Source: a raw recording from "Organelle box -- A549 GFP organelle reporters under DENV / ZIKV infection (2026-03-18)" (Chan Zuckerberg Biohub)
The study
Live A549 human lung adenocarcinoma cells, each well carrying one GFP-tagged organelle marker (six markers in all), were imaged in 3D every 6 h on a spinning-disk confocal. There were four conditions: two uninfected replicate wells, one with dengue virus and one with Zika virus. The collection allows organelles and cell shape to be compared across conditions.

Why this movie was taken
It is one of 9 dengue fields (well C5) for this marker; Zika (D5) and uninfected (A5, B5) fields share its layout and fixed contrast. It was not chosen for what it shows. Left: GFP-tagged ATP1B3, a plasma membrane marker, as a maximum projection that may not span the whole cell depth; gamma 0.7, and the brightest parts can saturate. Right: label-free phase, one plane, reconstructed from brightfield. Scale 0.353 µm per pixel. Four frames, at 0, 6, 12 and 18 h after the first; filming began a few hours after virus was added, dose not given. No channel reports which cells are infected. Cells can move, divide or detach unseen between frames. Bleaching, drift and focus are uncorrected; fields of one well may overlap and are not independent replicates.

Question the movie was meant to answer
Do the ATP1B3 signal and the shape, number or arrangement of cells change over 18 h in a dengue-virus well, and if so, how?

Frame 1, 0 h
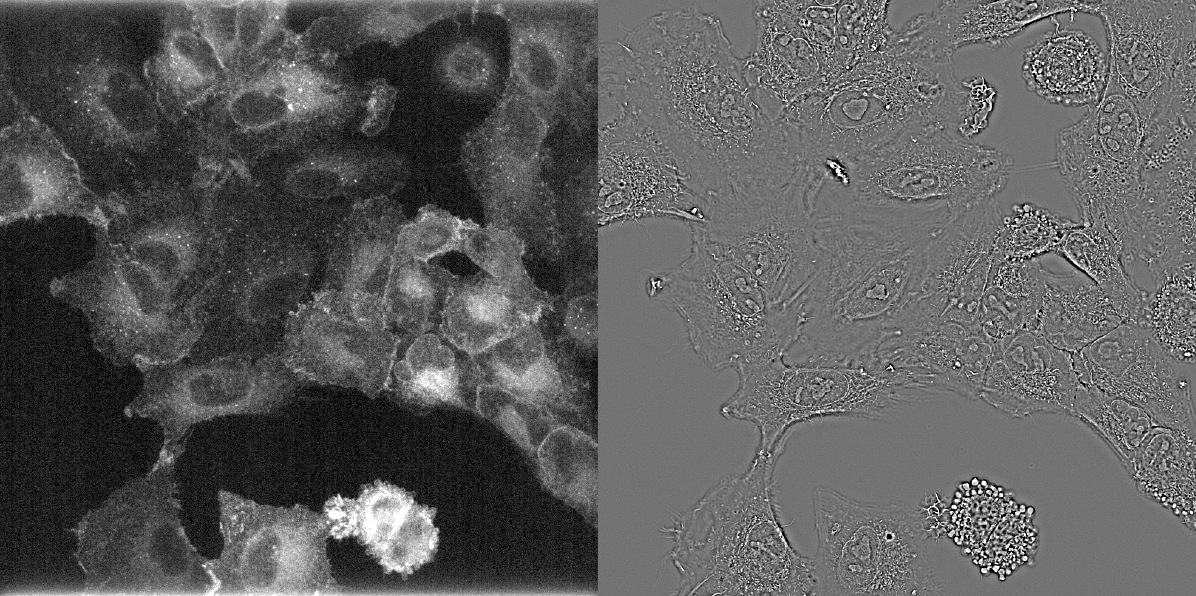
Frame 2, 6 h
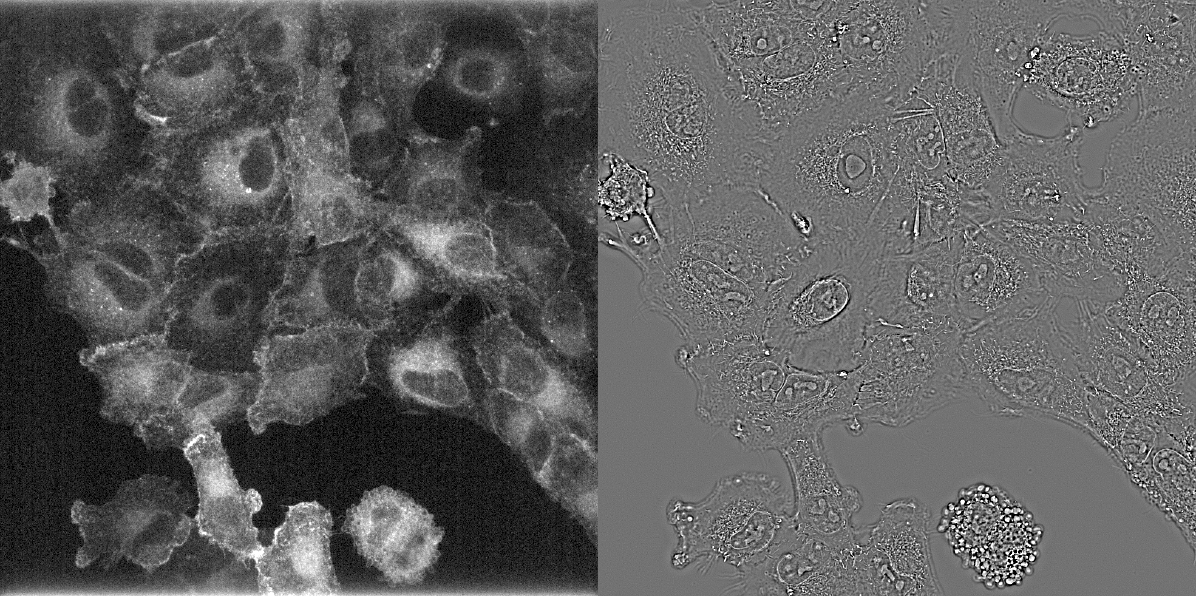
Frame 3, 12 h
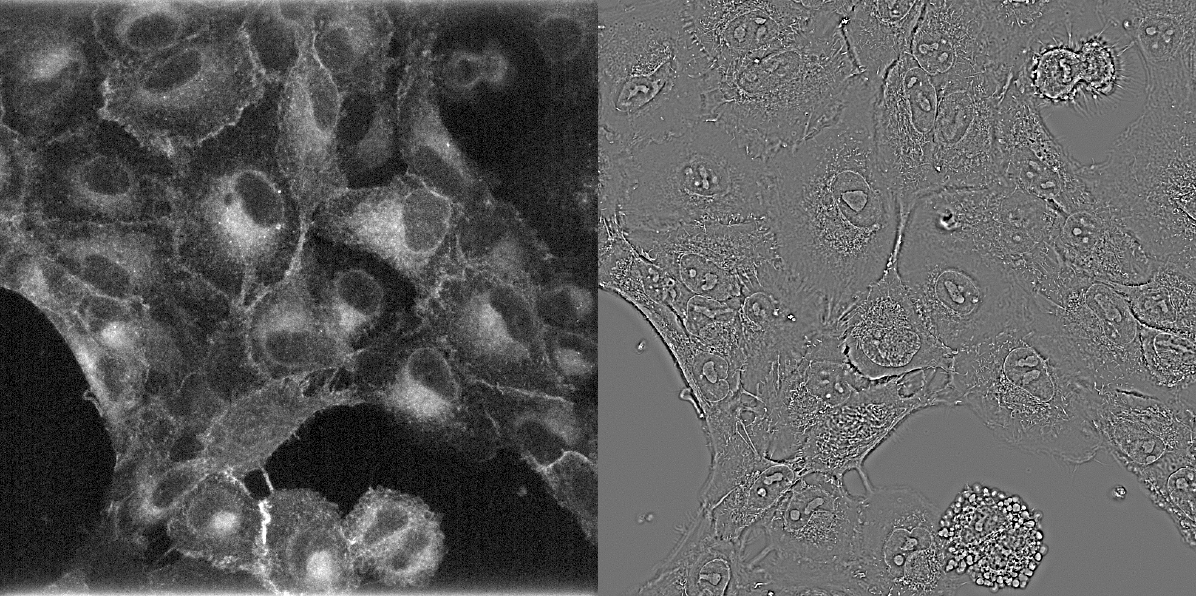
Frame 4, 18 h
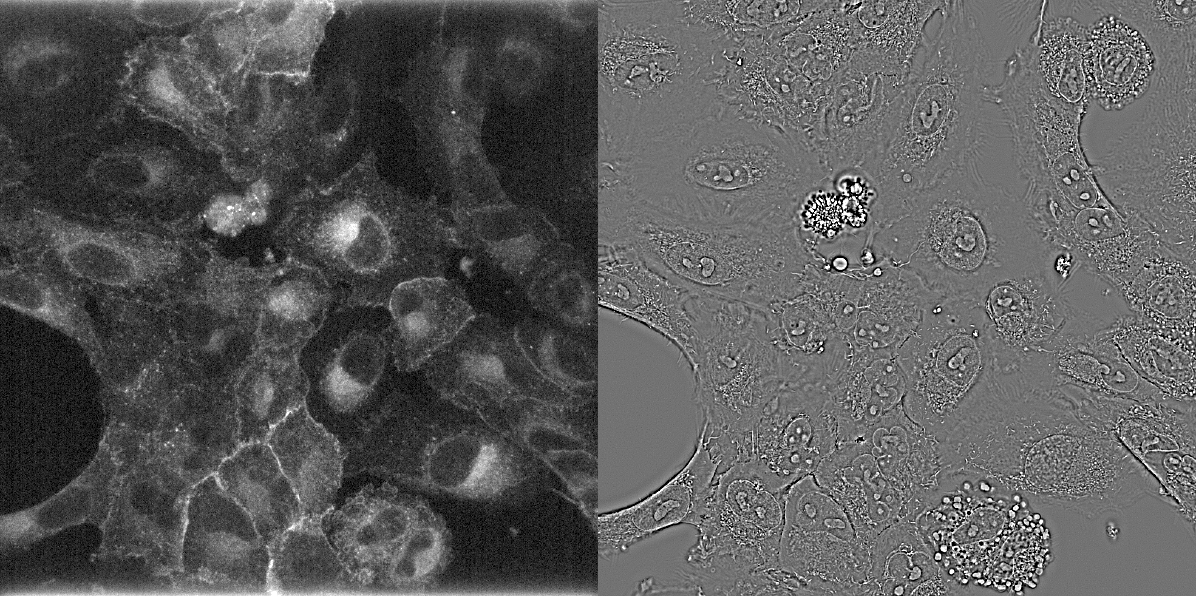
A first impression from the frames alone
Neighbouring cells seem to split into pool-rich, periphery-poor and border-rich, pool-poor states. Frames: at 18 h some cells have an intense pool while their surrounding lamella is almost as dark as open substrate, yet phase shows the area is cell-covered. Cells a cell-width away keep bright borders and only weak pools. A compact cell nearby has both, so the split is not absolute. Inference: the redistribution may be cell-autonomous, as expected if only some cells are infected or at different infection stages. The field-average dimming would then hide two populations. Thin lamellae, confluence and uneven transgene expression are alternatives.

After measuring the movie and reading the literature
Uneven ATP1B3 layout among cells, not two states
In the dengue well a few cells hold this membrane protein mainly beside the nucleus and a few others mainly at their borders, but most cells do neither; the first kind is as common in uninfected wells, the second is clearer in this one dengue field, and nothing shows which cells are infected.

First, what could not be tested: no channel marks infected cells, no z-stack or surface label is available, and dengue is one well. Infection as the cause is therefore untested.

ATP1B3, a beta subunit of the sodium pump, matures through the secretory pathway, so a pool beside the nucleus and a surface signal are both expected. The reader saw neighbours at 18 h with one or the other. The named cells do differ: pools of 438-720 against 291-308, and surroundings mostly 94-113 against 183-211, unsaturated. But only 3 of 28 cells meet the first description and 4 of 28 the second; 21 of 28 meet neither. One bordered cell has the sixth highest pool/periphery ratio, and the bordered cells' pools rank 4 to 11 of 28, so "pool-poor" is relative to the three brightest. Pool, periphery and border rise together here. Most dark lamella is still about twice open substrate, and one patch may be uncovered.

Two discrete states are not shown. For 51 cells in two dengue fields one component is preferred; the test detects wide gaps but misses modest ones. One uninfected field leaned towards two components, which also does not favour infection as the cause.

The comparison with controls is mixed. Pool-rich/periphery-poor cells are as frequent in uninfected fields (7/80) as in dengue (6/54; p=0.77). Border-rich/pool-poor cells are more frequent in dengue at a strict threshold (6/54 against 1/80, p=0.017) but not at looser ones (p=0.12, 0.43). I first left an uninfected bordered cluster uncounted; correcting this weakened the difference. Pool/border is lower in this field than in controls (p=0.005), but not in the second dengue field (p=0.52). Four of the six border-rich cells are in this field, three in one contiguous group, where local contact or clonal origin could act.

The pool is also more concentrated in the dengue well (8 of 8 jitter runs, p=0.005-0.024), but the second field carries it; this field alone gives p=0.19-0.51 and Zika 0.16-0.44.

My reading, an inference, is continuous variation in expression, thickness and contact. Maximum projection and gamma could produce much of it, since thick perinuclear regions and steep shared borders are favoured over thin lamella. A dengue effect is neither shown nor excluded.

The record has no paper. The nearest opened work is PMC7073107, where CO2 retains the pump beta subunit inside A549 and alveolar cells; PMC5826272 shows uneven virus load, and PMC8648732 Golgi dispersal in other infected cells. I found no report on ATP1B3 in dengue; what is left as new is a one-well lead.

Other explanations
1. Infected against uninfected (or early/late) cells make two states (about 10%). For: border-rich cells in excess at strict threshold; virus RNA varies greatly between cells (PMC5826272). Against: equal pool-rich frequency in uninfected wells; no bimodality; excess depends on threshold. The decisive test, viral antigen with surface ATP1B3 in the same cells, cannot be run here.
2. A graded well-level effect without two classes (about 20%): more concentrated pools in the dengue well. For: a check, p=0.005-0.024 in 8 of 8 jitter runs. Against: this is carried by dengue field 3; this field alone p=0.19-0.51, Zika p=0.16-0.44; one well.
3. Projection and display contribute (about 50%, not exclusive): the maximum projection may omit depth and favours thick perinuclear parts and steep double-membrane borders; gamma 0.7 and black-point clipping darken thin lamella. It could produce much of the apparent contrast; the z-stack test cannot be run here.
4. Uneven reporter expression contributes (about 50%): pool, periphery and border rise together in most fields. It does not alone explain extreme ratios.
5. Cell contact or clone contributes to bright borders (about 50%): the bordered cells are one contiguous group. Against: some free edges are bright too.

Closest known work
Nearest opened: PMC7073107 (passages): high CO2 retains Na,K-ATPase beta subunit in the ER and lowers surface amount in A549 and primary alveolar cells. Same: cell type, protein family, inside-versus-surface balance. Differs: CO2 not virus, biochemical averages, no neighbour split.
PMC5826272 (passages): dengue/Zika RNA differs extremely between cells of one culture. Same: viruses, heterogeneity. Differs: transcriptomics, no protein localisation.
PMC8648732 (passages): dengue/Zika expand and disperse GM130 Golgi staining in BHK-21, Vero and mosquito cells, images at 48 h. Same: viruses, juxtanuclear secretory compartment. Differs: direction, cells, marker, time.
Abstract only: PMC7363852, Na,K-ATPase inhibitors block Zika; PMC8192048, pump maturation through ER and Golgi.
Left as new: only a single-well, threshold-dependent lead on ATP1B3 layout in dengue-exposed A549; no paper found on it.

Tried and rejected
My first count gave border-rich 6/51 dengue against 0/70 uninfected (p=0.005) and 6/51 against 1/70 field-relative (p=0.041). It had left the bordered lower-right cluster of un2_0 without nuclei, which favoured a difference; with 13 more nuclei across five fields it is 6/54 against 1/80. My earlier statement that uninfected fields show the same split was too strong and is withdrawn for the border-rich half. The added nuclei were also placed by eye, with condition known.
Bimodality: not found in dengue, low power for small gaps. Trade-off between pool and periphery: not seen. Area as cause: inconsistent. Saturation: negligible at 18 h. Pool fractional area: lower for dengue field 3 (p of 0.004 or less), p=0.02-0.11 here, not Zika. Nearest-nucleus territories are not true outlines. No tracking over 6 h gaps. A folder 'other10' appeared in the listing; I had not opened that movie and did not use it. All p values are uncorrected and treat cells as independent.

